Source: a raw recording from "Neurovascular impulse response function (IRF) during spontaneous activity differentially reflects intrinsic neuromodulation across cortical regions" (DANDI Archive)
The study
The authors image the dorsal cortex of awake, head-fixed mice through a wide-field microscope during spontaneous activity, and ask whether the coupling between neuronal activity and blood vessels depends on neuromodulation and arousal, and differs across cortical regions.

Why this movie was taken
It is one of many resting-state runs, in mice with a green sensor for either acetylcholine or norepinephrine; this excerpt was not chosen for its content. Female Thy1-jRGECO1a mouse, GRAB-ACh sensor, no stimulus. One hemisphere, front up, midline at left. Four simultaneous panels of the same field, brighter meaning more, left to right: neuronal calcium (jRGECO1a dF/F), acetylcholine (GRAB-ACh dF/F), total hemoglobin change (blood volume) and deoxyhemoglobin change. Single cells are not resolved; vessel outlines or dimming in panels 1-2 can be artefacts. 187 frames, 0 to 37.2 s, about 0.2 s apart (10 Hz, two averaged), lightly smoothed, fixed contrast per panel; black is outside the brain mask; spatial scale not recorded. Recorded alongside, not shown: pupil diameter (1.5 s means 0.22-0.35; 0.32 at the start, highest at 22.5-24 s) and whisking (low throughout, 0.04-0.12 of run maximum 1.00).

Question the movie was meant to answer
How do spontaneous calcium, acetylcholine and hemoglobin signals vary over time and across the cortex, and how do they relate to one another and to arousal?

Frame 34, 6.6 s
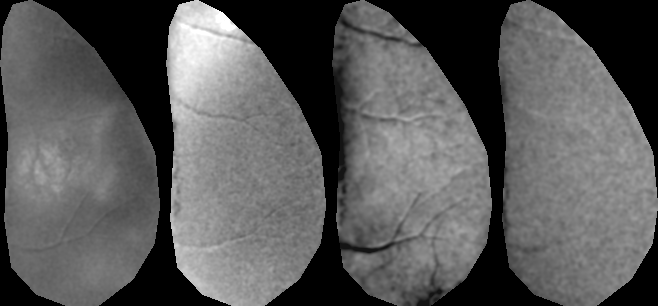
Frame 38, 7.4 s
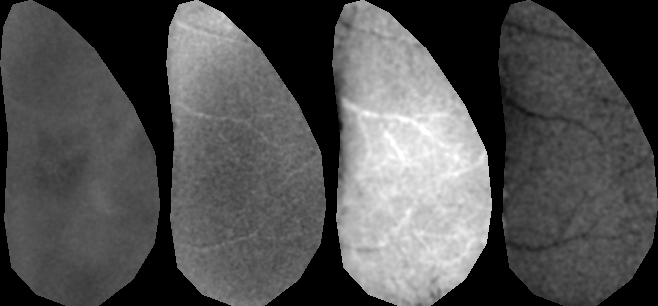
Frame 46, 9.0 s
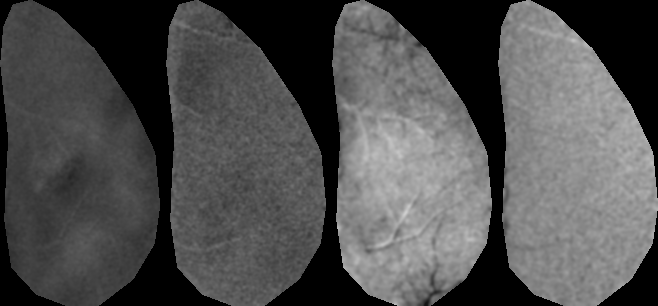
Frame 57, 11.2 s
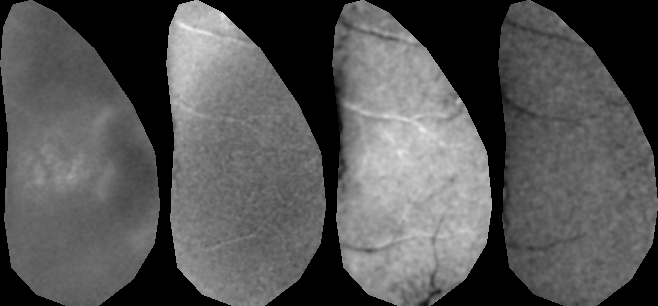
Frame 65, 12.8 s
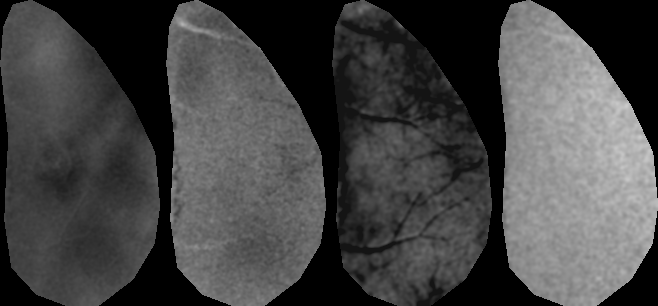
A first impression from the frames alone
Brain displacement appears to accompany medial-firing and acetylcholine bursts despite low whisking. Seen: in total hemoglobin, vessels take on paired light-dark edges and the midline rim darkens at many moments when medial calcium and frontal acetylcholine are raised (6.6, 11.2, 14.8, 20.0, 21.2, 34.0, 35.0 s). The rim is not dark, or is bright, at some low-acetylcholine moments (32.8, 36.0 s). Known: the brain shifts in the skull during body movement. Inference: the bursts may mark small trunk, hindlimb or postural movements that the whisker measure misses. That would explain firing in probable hindlimb/trunk cortex, the cholinergic surge and a shared vascular drive together. The same displacement or tilt could also distort the frontal acetylcholine gradient.

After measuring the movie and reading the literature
Brain jitter loosely accompanies bursts; midline blood dips
In a resting mouse the imaged brain surface jitters slightly, somewhat more at bursts of acetylcholine but in no fixed direction and not reliably in other recordings, while a blood-signal drop along the midline follows the bursts in three of six recordings and may be either real venous emptying or motion.

What the claim most needs, a record of body movement, axial motion and raw reflectance registration, is not available. The first reader saw paired vessel edges and a dark midline rim, and read both as brain displacement at bursts of medial firing and acetylcholine. Both signs are in the pixels; a single cause is not established.

The paired edges behave like rigid in-plane displacement. Vein gradients add 18% of explained high-passed variance, against 0.2% for shifted gradients, and opposite halves of the hemisphere agree at 0.95-0.98. The displacement runs through quiet time too, and its slow correlation with calcium and acetylcholine is about 0.25, or 0.15 and 0.12 without the large event. At acetylcholine onsets in this clip, displacement steps are about 30% larger than chance (12 of 17 above the typical step, p=0.017) but have no consistent direction (p=0.80). None of five other movies shows a larger step, although some are underpowered by an injected-step control. This is limited support for the reader, and corrects my earlier insensitive test.

The midline rim follows acetylcholine more strongly over this clip (r=-0.73). Event by event it is less regular: it falls at 10 of 17 onsets here, with a mean of -0.168 uM beyond chance. The dip is significant in 3 of 6 movies, from 2 of 4 mice, and 35 of 57 onsets; the same mouse's second movie does not show it. In this clip the rim does not follow displacement slowly (r=-0.16), and its fast link to acetylcholine survives displacement regression, although displacement explains 25% of its fast variance. In four other movies rim and displacement do covary (absolute r 0.48-0.72), so they are not generally independent.

I favour, as an untested inference, an early blood loss from medial draining veins at small arousal or movement events. PMC11931294 reports this kind of dip at locomotion onset; what would be new is only its timing against acetylcholine transients at rest. Weak coupling in medial vein segments (r=-0.20) speaks against it. Axial motion or bone-edge shading could give the same rim, and optical or correction crosstalk is not fully excluded, because interior blood signal also dips in some tests.

Displacement does not account for calcium-acetylcholine coupling here (0.81 to 0.76); distortion of the frontal gradient was not tested. The source abstract mentions neither sign, and the full paper could not be read. Overall: real residual motion loosely tied to bursts, plus a possible new case of a known venous response.

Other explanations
Rival 1, first reader's: small trunk, hindlimb or postural movements shift the brain at bursts and produce both signs. For: larger onset steps here (p=0.017), a sign bias at high ACh, slow associations in 3 other movies, ACh vs low whisking r=0.66, rim covarying with displacement in 4 other movies. Against: no onset step-size effect in 5 others (some underpowered); direction inconsistent here; |disp| vs whisking 0.24. Body part untested. About 30%.
Rival 2, axial motion, tilt or bone-edge shading as the rim's cause: near-zero lag, lateral rim also falls 14/17; much weaker laterally. Not excluded; about 35% for the rim.
Rival 3, fluorescence leak into 525 nm or hemoglobin-correction crosstalk: about 15% for the rim. For: zero lag; interior HbT is not flat everywhere (main lateral-ACh onsets -0.464 uM, p=0.025; hemisphere-wide fall with fast calcium; dips in the other2 and other5 onset averages). Against: the midline excess over adjacent tissue; rim vs distant lateral ACh -0.38.
Rival 4, channel timing or misregistration contributing to paired edges: HbT and HbR dipoles anti-correlate (-0.48 y, -0.81 x), unexpected from simple common translation; template offset could do this too.
Rival 5, ACh- or NE-linked vasoconstriction: may explain the slow frontal-medial HbT fall (a check maps), too slow for 0.2 s.

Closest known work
PMC11931294 (opened, passages) is nearest: at locomotion onset HbT falls early in large midline draining veins and meningeal vessels, before cortical HbT rises. Same: midline location, sign, early timing. Different: no ACh there; here low whisking, locomotion unmeasured, 3 of 6 movies. Left as possibly new: the timing against ACh transients at rest.
PMC10942541 (opened, passages): locomotion-linked three-dimensional meningeal deformation; two-photon, running.
PMC8802326 (opened, passages): small body and posture movements drive hemodynamic signals and need monitoring; no ACh or displacement-burst link.
PMC4181491 (not opened, abstract): most dural vessels constrict during locomotion.
PMC11177117 (opened, passages): related method, reports high resting Ca-ACh correlation.

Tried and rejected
My own earlier conclusion that displacement is not locked to onsets: withdrawn for this clip, since the window-maximum test was insensitive and the step test is positive. My earlier repeat count of 3 of 5 for the rim used a window minimum; the unbiased mean step gives 2 of 5. Noise as the source of the dipoles: rejected by split halves and rolled templates. Displacement as the source of Ca-ACh coupling: 0.81 becomes 0.76 after dipole regression, 0.71 with the rim too; in other6 it falls 0.88 to 0.81 to 0.56.
Processing: two-frame averaging and 1-1.5 px smoothing blur timing to 0.2 s and edges to a few pixels but cannot by themselves create onset locking. Two-sided temporal high-pass and onset selection can shape lags; circular-shift nulls control for the average only. The four colours are recorded as a cycle, so timing offsets and the authors' hemoglobin correction could create or share dipoles. Excerpts of about 37 s limit power (3-17 onsets per movie). Dark clipping above 1% of HbT pixels occurs only at 6.6 and 12.6-13.2 s. P values are not corrected for multiple tests.

